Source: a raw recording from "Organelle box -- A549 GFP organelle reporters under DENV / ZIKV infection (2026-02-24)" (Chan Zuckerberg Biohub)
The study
Live A549 human lung adenocarcinoma cells, each well carrying one GFP-tagged organelle marker, were imaged in 3D every 6 hours on a spinning-disk confocal in four conditions: two uninfected replicate wells, one Dengue-virus-infected well and one Zika-virus-infected well. The collection allows organelles and cells to be compared with and without infection.

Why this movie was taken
It is one field of an uninfected control well (B2), one of 17 uninfected fields with this marker, and was not chosen for what it shows. Left panel: GFP-tagged TOMM70, a mitochondrial outer membrane marker, as a maximum projection that may not span the full cell depth; shown at reduced size with gamma 0.7 and fixed contrast, so the brightest parts can saturate. Right panel: label-free phase of the same field, one plane. Scale 0.352 µm per pixel. Only 4 frames, at 0, 6, 12 and 18 h after the first frame, so cells can move, divide or detach unseen between frames. No correction for bleaching, drift or focus; no nuclear or membrane channel is shown.

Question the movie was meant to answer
Without virus, do the TOMM70-labelled mitochondria and the cells' number, shape and coverage change over 18 h, and if so how?

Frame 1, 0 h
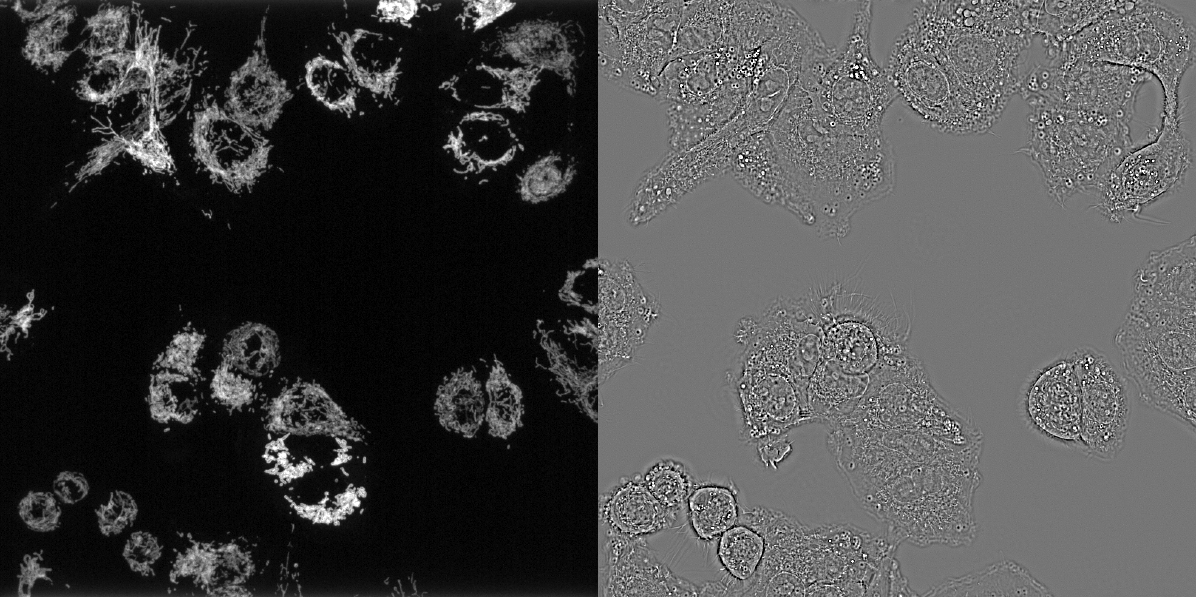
These A549 lung carcinoma cells are growing as an uninfected, subconfluent culture, in flattened islands that cover about 60% of the field and leave bare substrate they could still spread or divide into. Their GFP-tagged TOMM70 sits in the mitochondrial outer membrane, where, from other work, it receives chaperone-bound precursor proteins, especially metabolite carriers, for import, and also takes part in antiviral MAVS signalling (PMC7583919). The tag therefore outlines mitochondria but does not report respiration or membrane potential. Mitochondria constantly fuse, divide and travel along microtubules, so their layout tends to follow cell shape. This well tests how far that layout and the cells' coverage change without virus.

Most cells are spread, and their mitochondria form dense networks of threads and short rods around dark nuclear regions, thinning toward the spread margins seen in phase. In the elongated cells of the upper island, mitochondria run in parallel bundles along the processes, probably on microtubules. The lower part of the central island holds much brighter, clumped mitochondria in two masses around two nuclear regions, so probably two neighbouring cells or one with two nuclei. Higher tag expression is a likely cause, and similar brightness lies at the top edge of the field. Four compact, rounded cells near the lower island retain labelled mitochondria; they may be weakly attached or recently divided. A fifth rounded cell sits on the central island, ringed by fine fibres. An isolated, closely apposed pair could be sisters, but no division has been seen.

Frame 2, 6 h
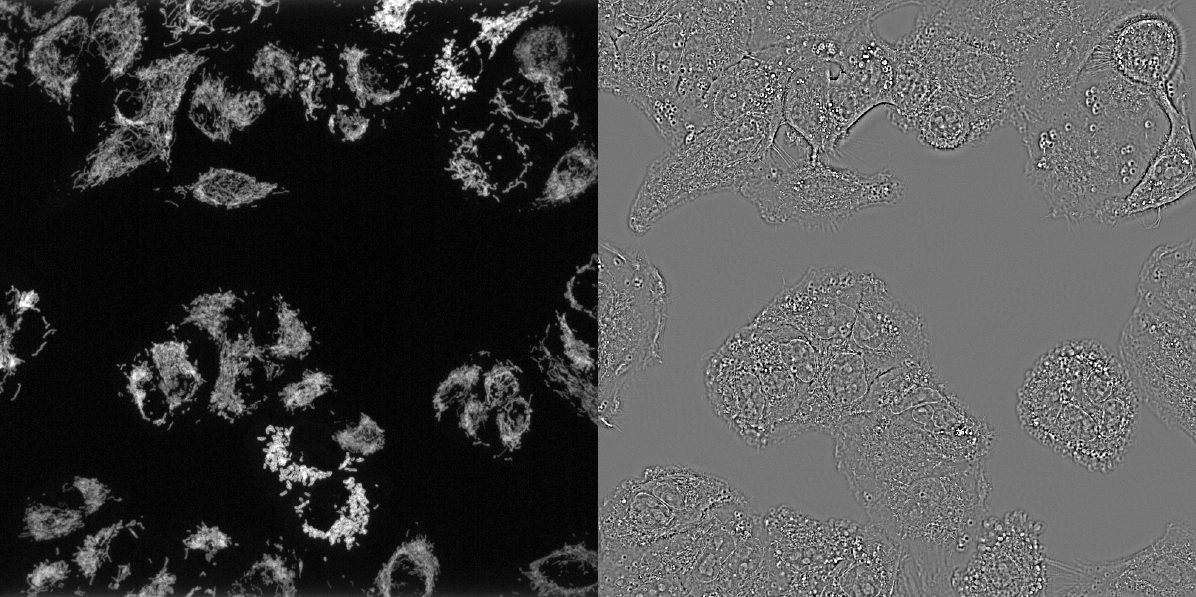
The culture expands and remodels without infection: cells spread, rearrange and probably divide, raising coverage from about 60% to 71%, and their mitochondria move with them. The clearest gain in cell number is in the isolated right-hand pair. In its place is a group of four mitochondrial masses, with several nuclear outlines in phase, as expected if both cells divided. No mitosis was caught. The group's edge already touches the thin margin of the cells beside it.

The four rounded cells by the lower island are no longer compact; flattened cells with open mitochondrial networks occupy their place. They probably re-adhered and spread, which argues against dying cells, though identities cannot be traced across 6 h. The round cell on the central island has also gone, and flattened cells with separate mitochondrial masses lie there. Its fine fibres may have been retraction fibres, which hold mitotic cells loosely to the substrate (PMC7423972), so mitotic rounding and division is plausible but unseen.

At the edge of the upper island, a cell body now fills what was mostly thin margin, its mitochondria drawn into a spindle-shaped network. The neighbouring parallel bundles have become a meshwork, probably following cell movement. At upper right, a tethered cell has rounded up, either before mitosis or through lost adhesion. The bright, clumped mitochondria persist in the central island. Bright short fragments also lie in cells near the top, where equally bright signal touched the field edge at 0 h; they may be cells moving into view. Fragmentation alone would therefore not indicate virus. Large gaps remain.

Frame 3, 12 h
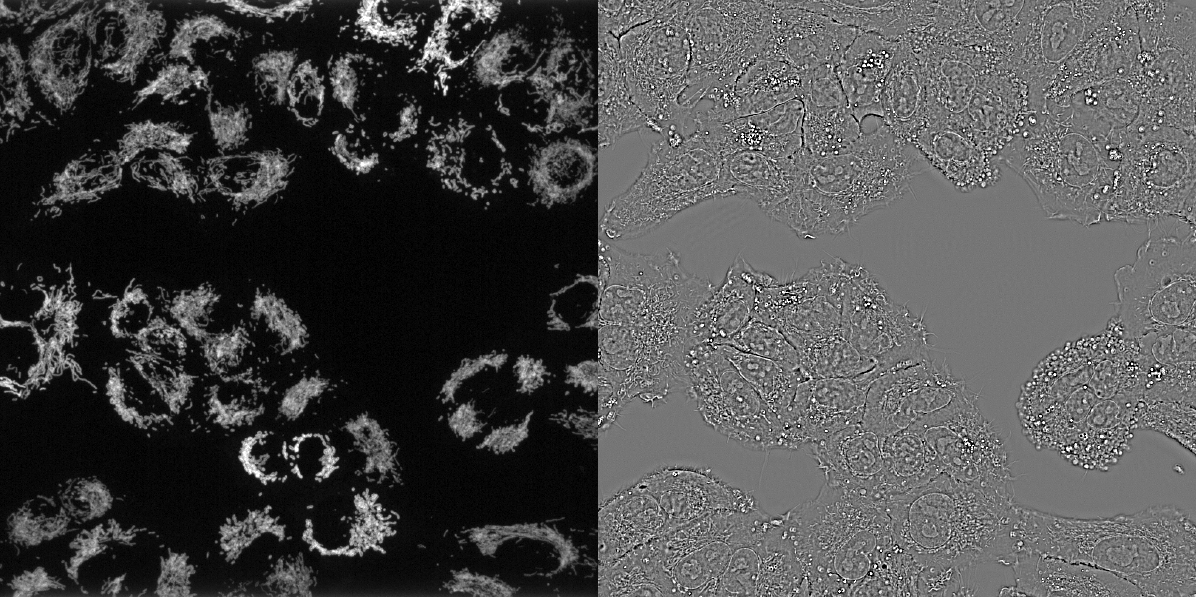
The culture becomes more crowded as cells spread into bare substrate and probably divide, and coverage rises from about 71% to 82%. The cell at the left edge has advanced until it meets the central island, its mitochondria now long threads reaching into the new margin. Two nuclei lie against this one network, with no clear boundary between them in phase, so it is either binucleate or two closely joined cells. The compact right-hand group, which only touched its neighbour's margin at 6 h, is now joined to it along a broad front. Four mitochondrial masses surround a cluster of nuclei there, so the gain seen at 6 h has lasted. The broad central gap stays open. On the upper island's free edge, the spindle-shaped network has given way to broader, open networks around nuclei, as expected when cells flatten.

The strongest hint of division in this interval is in the central island, where two small, bright cells lie side by side in place of one larger bright mass. Their summed TOMM70 signal is within about a tenth of that mass at 6 h, and they share it almost equally, as sisters would, but no mitosis was caught. The other bright cell below them keeps a single large nucleus. The rounded upper-right cell is gone and flattened cells occupy its place, so it probably re-spread, perhaps after dividing. Bright or fragmented mitochondria persist in some spread, attached cells, consistent with normal cell-to-cell variation.

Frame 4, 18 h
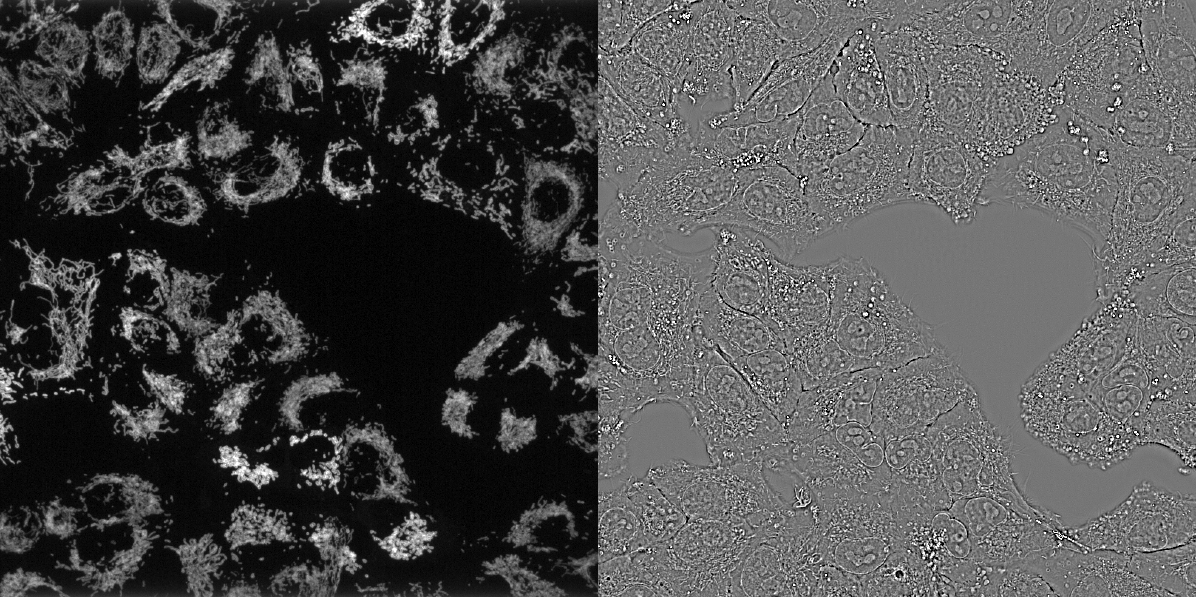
The uninfected culture keeps closing its gaps, and coverage reaches about 89%. Cells of the upper and central islands have spread toward each other and now meet on the left through thin margins, while the left-edge and lower cells have reduced the channel between them to a small bay. Bare substrate remains mainly in the central pocket and the strip running from it below the right-hand group. Nuclear outlines and cell bodies number roughly 60, against about 35 at 0 h. Covered area per nucleus has therefore not grown (about 670 against 750 µm²), so flattening alone cannot explain the closure. Added cells must account for most of it, by division or by entry from outside the field.

Mitochondria follow the new shapes. The left-edge network of long threads has spread further around its two nuclei, and at the central island's free margin a compact mass has become a crescent beside a nucleus. The two bright cells remain attached neighbours, still similar but less evenly matched than at 12 h. Their mitochondria are short and chunky, gathered in the brighter cell to one side of a deeply constricted nuclear outline, probably from fission, stress or high tag expression. Below them, the third bright cell's mass is smaller, with another cell of short rods beside it; division is possible but the identities are uncertain. A refractile granular cluster there lies against an indented but intact nucleus, so a dying cell is not shown.

Over 18 h, coverage and cell number changed most, without culture-wide mitochondrial fragmentation or net cell loss.

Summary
A549 cells adhere, crawl, flatten and probably divide into bare substrate, and their TOMM70-tagged mitochondria are rearranged with them, probably along microtubules. At 0 h the cells formed separate islands covering about 60% of the field, with thread-like networks around nuclei and parallel bundles in elongated cells. By 6 h the four rounded lower cells had given way to flattened ones, probably by re-spreading, the isolated right-hand pair had become a group of four that touched its neighbour, and the parallel bundles had become a meshwork. By 12 h the left-edge cell had reached the central island. Two small bright cells stood where one bright mass had been and together carried about the same signal, which fits division, although no mitosis was caught. By 18 h the upper and central islands had met on the left, leaving mainly a central pocket and its side strip, with a small bay on the left. Mitochondria ran as long threads in the left-edge cell and curved around nuclei elsewhere. Bright, chunky mitochondria persisted in a few attached cells. TOMM70 shows where mitochondria are, not how well they work.

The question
The movie answers partly. Without virus, coverage clearly rose, from about 60% to 71%, 82% and 89%; three other uninfected fields, two of them in another well, rose by 23 to 28 percentage points. Cells changed from a mixture of rounded and spread forms to mostly flattened, touching ones. Nuclear outlines and cell bodies rose from roughly 35 to 60, so covered area per nucleus did not grow and added cells, not flattening alone, filled the gaps. These are rough hand counts, and division, entry from outside the field and unseen loss cannot be separated without a nuclear marker or closer frames. Mitochondrial layout changed with cell shape, with no culture-wide shift to fragmentation or collapse around nuclei. Mitochondrial mass per cell, fusion rate and function remain unanswered, and one uninfected field cannot show what a virus would change.

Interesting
1. The isolated right-hand pair at 0 h is a group with four mitochondrial masses at 6 h, and still at 12 and 18 h, with a cluster of several nuclei. This suggests that both cells divided within 6 h of each other, with fairly high confidence because the group was still almost isolated at 6 h, though no mitosis was caught. A nuclear marker and 10-minute imaging would test it.

2. A broad, flat cell in the upper right has sparse, short mitochondria by 18 h, where a more connected ring surrounded a nucleus at 0 h, while cells beside it keep denser networks. Its nucleus stays outlined in phase. If it is one cell, mitochondria can thin out and fragment as a cell spreads, without death. Confidence is moderate, as identity rests on position. Tracking with a membrane-potential dye and DRP1 inhibition could separate stress from a fission bias; comparing tag levels would test overexpression.

3. Refractile granules crowd the right-hand group from 6 h and the margins of a few other cells, though a change in phase focus between frames alters how they look. They could be lipid droplets, lysosomes or lamellar body-like organelles, since A549 cells serve as a model of alveolar type II cells (PMC7846596). Confidence in their identity is low; BODIPY, LysoTracker and ABCA3 staining would distinguish them.

